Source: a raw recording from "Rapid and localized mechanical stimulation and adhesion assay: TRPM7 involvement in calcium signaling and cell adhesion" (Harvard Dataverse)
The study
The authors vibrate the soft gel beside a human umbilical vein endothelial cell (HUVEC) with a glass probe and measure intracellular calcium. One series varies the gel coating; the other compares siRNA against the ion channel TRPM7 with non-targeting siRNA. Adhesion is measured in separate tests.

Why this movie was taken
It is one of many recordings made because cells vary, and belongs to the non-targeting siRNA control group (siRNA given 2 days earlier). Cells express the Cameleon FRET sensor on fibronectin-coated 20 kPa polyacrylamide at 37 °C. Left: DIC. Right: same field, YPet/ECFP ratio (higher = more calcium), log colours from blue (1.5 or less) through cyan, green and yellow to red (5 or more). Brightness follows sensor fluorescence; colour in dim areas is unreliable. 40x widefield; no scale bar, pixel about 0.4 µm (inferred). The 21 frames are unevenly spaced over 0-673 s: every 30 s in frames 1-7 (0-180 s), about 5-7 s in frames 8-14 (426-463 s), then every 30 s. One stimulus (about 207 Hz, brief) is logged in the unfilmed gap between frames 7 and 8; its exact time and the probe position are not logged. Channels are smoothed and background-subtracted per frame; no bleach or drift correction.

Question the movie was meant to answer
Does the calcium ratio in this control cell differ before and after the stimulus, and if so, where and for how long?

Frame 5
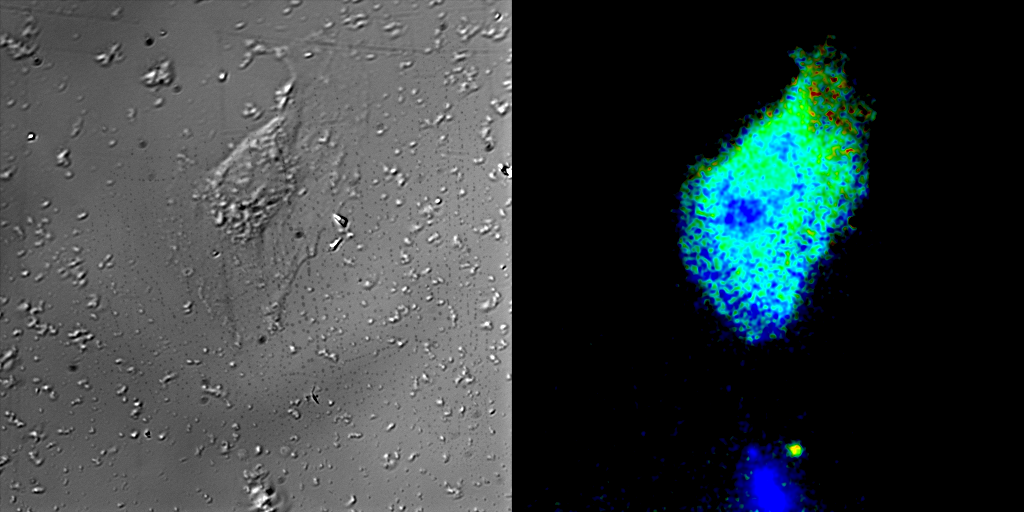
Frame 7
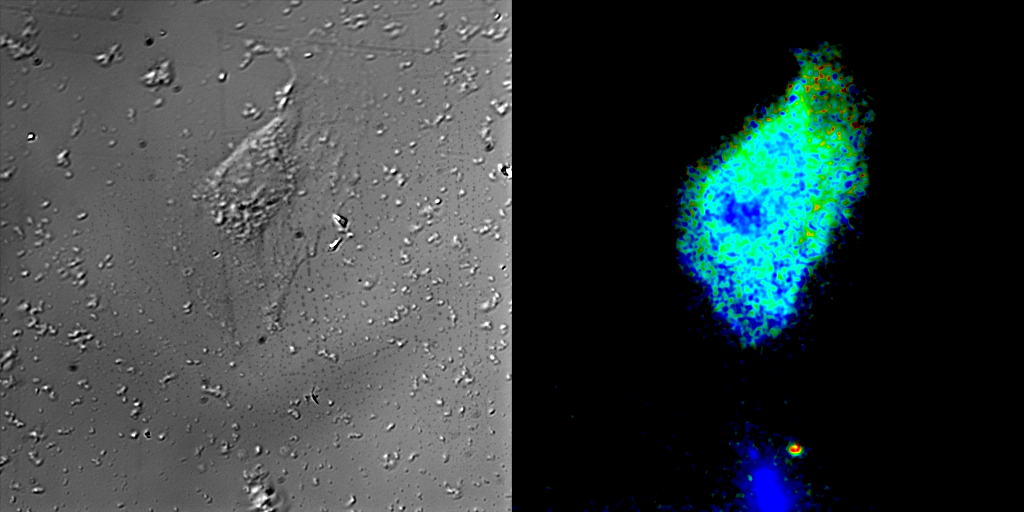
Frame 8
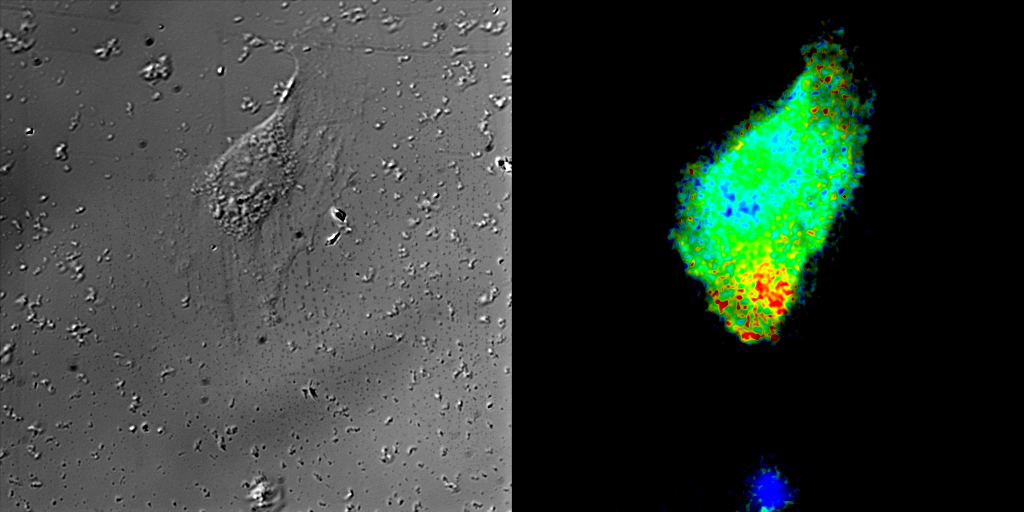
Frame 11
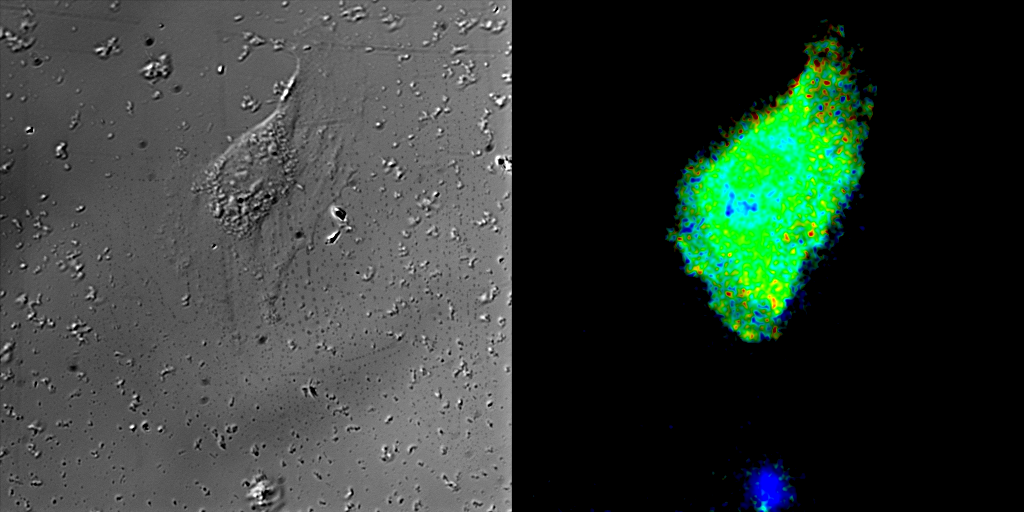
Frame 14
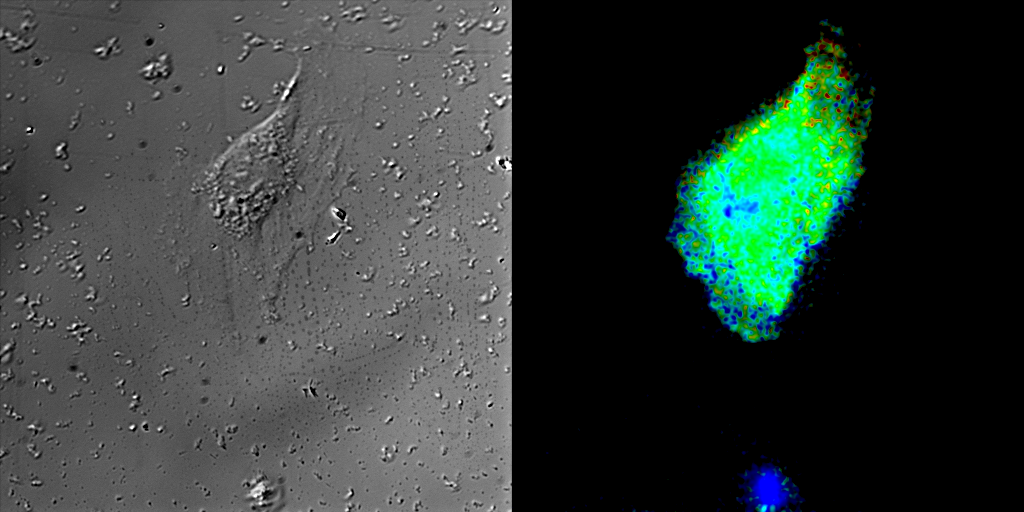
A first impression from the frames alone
Strong calcium rise stays at the probe-facing end and collapses within tens of seconds, with only a small delayed rise in the body. Seen: in the first frame after the stimulus (426 s real time) the probe-facing end averages about 3.8 against 1.9 at rest, the body about 2.4 against 2.1, and the opposite end is nearly unchanged. The end has lost about half of its excess after 15-20 s and about four fifths by 463 s. The body peaks later, at about 2.55 near 440 s. No steep wave crosses the cell. Established: earlier work on vibrated gels found mostly global responses in untreated HUVECs, and mostly local ones when phospholipase C was blocked or the ER was emptied [PMC3203865]. Inference: this cell shows a brief local source with buffered diffusion and pumping, and little ER amplification. Stretch-activated entry, local IP3-driven release and a quickly resealed tear all remain possible. A global wave that ended before frame 8 is also possible but would have to have spared the far end.

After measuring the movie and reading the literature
Calcium jump beside the probe, as paper describes
After the gel was shaken beside it, this cell's calcium was strongly raised at the end facing the probe and mostly fell back within about 40 s, while the rest of the cell rose slightly and later; the study's authors already describe a rise mainly beside the probe as the usual response.

What cannot be settled comes first: the cause. No calcium-free, drug, dye or continuous-imaging test can be run on these files, the two sensor channels cannot be separated, and the one mechanism test I could run did not decide.

What is seen is firm. The probe-facing end goes from a ratio of about 1.9 to 3.8 in the first frame after the stimulus, loses half its excess in 20 s and about four fifths in 37 s. By distance, the first-frame rise falls from 100 % to 5 %, against baseline scatter of about 1 %. The contrast along the cell is 47.5 log-% with at most 3.9 in pre-stimulus frames. Drift, dim pixels and clipping do not produce it. Regional averaging hides pixel noise but cannot create the gradient, which is visible in single frames. The unfilmed gap hides the onset and true peak.

Against the first reader, the far end is not spared: it starts 5-7 % up and reaches 10-16 %, as does the body, while the near end falls. By 493 s the whole cell is 9-15 % up. This slow part is not larger in dim pixels, which argues against background error; focus or bleaching could still contribute.

Removal alone fits the later frames poorly. Diffusion plus removal fits well, but so does removal plus a weak uniform source with no diffusion (normalised SSE 0.126 and 0.136). The body rise therefore neither requires nor excludes store release, and "little ER amplification" is unproven. Stretch-activated entry is inferred from earlier drug experiments.

A probe-side rise occurs in 4 of 6 cells: 2 of 4 non-targeting and 2 of 2 TRPM7. One control rises slowly and uniformly; another shows no rise after its first stimulus and only a marginal contrast after its second. Probe side was visible in only two movies. Also against a simple local class, both TRPM7 cells pass from local to just global by the 2011 rule when maxima are used, and the lagging whole-cell part is absent in 2011-01-06_NONTARG-D1-C1. I claim nothing beyond these six cells.

The 2015 paper states that in most cases calcium rises near the probe tip with a weaker response farther away, and captions Fig 3 as typical of this. The first reader's contrast with mostly global responses comes from a different device, so a local response here is no sign of unusual store handling.

The finding is real and already described. What is left is a lagging, minutes-long component, clear in one cell and with ordinary explanations.

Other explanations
1. Store release, local or weak and cell-wide. For: PMC3203865 implicates PLC and the ER in global responses; a uniform source without diffusion fits this cell as well as diffusion does. Against: U73122 or thapsigargin left mainly local responses there, so a local rise does not need it. About 35 % for a material contribution.

2. Quickly resealed membrane tear. For: strain near 50 %. Against: no lasting change seen in the DIC frames viewed; micro-injury in osteoblasts gave global elevations (PMC4168753). No dye test possible; about 10 %.

3. Whole-cell wave over before frame 8; the stimulus time is not logged. Against: body and far end still rise after frame 8 while the near end falls. About 5 %.

4. Artefact. Local rise: under 3 %, from baseline scatter, registration, bright-pixel restriction and the direction test. Slow uniform part: about 15 %, because focus and bleaching are uncontrolled, although it is not larger in dim pixels.

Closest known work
Nearest: PMC4422584 (opened): same dataset and effect, described as typical; one near-probe ROI. Left over: the profile and the lagging, minutes-long whole-cell part, with untested cause.
PMC3203865 (opened): same laboratory, cell type and sensor; lateral-vibration probe 13 um away. Untreated cells 80 % global, 20 % local, local meaning the far third rises less than half the near third; the Fig 2B caption describes close, middle and far traces of a local response. By that rule this cell is local (far/near 0.13 at frame 8, 0.27 at maxima). The two TRPM7 cells are local in the first frame (0.32, 0.29) but just global at maxima (0.63, 0.52).
PMC4168753 (opened): AFM on osteoblasts; deformation gives local elevations recovering in about 2 s, injury gives global ones; both need external calcium and are blocked by gadolinium. Different cell and stimulus.
PMC4337650, PMC8429465, PMC6685976 (search abstracts only): membrane versus ER calcium, TRPM7 microdomains, Piezo1 flickers; related mechanism, different stimulus.

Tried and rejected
Pre-imaging global wave: body and far end still rising after frame 8. Drift: registered, effect stays. Dim-pixel noise or additive background: bright pixels show the same near-end and body rises. Removal alone: poor fit. My own earlier inference that the better diffusion fit favours diffusion: withdrawn, since removal plus a uniform source without diffusion fits equally well. A check, a slower version of these tests, returned no output and was replaced by checks. Registration failed for frame 1 of the main movie (probe glare), so it was left out of the baseline. Non-targeting versus TRPM7 was not tested; too few cells.

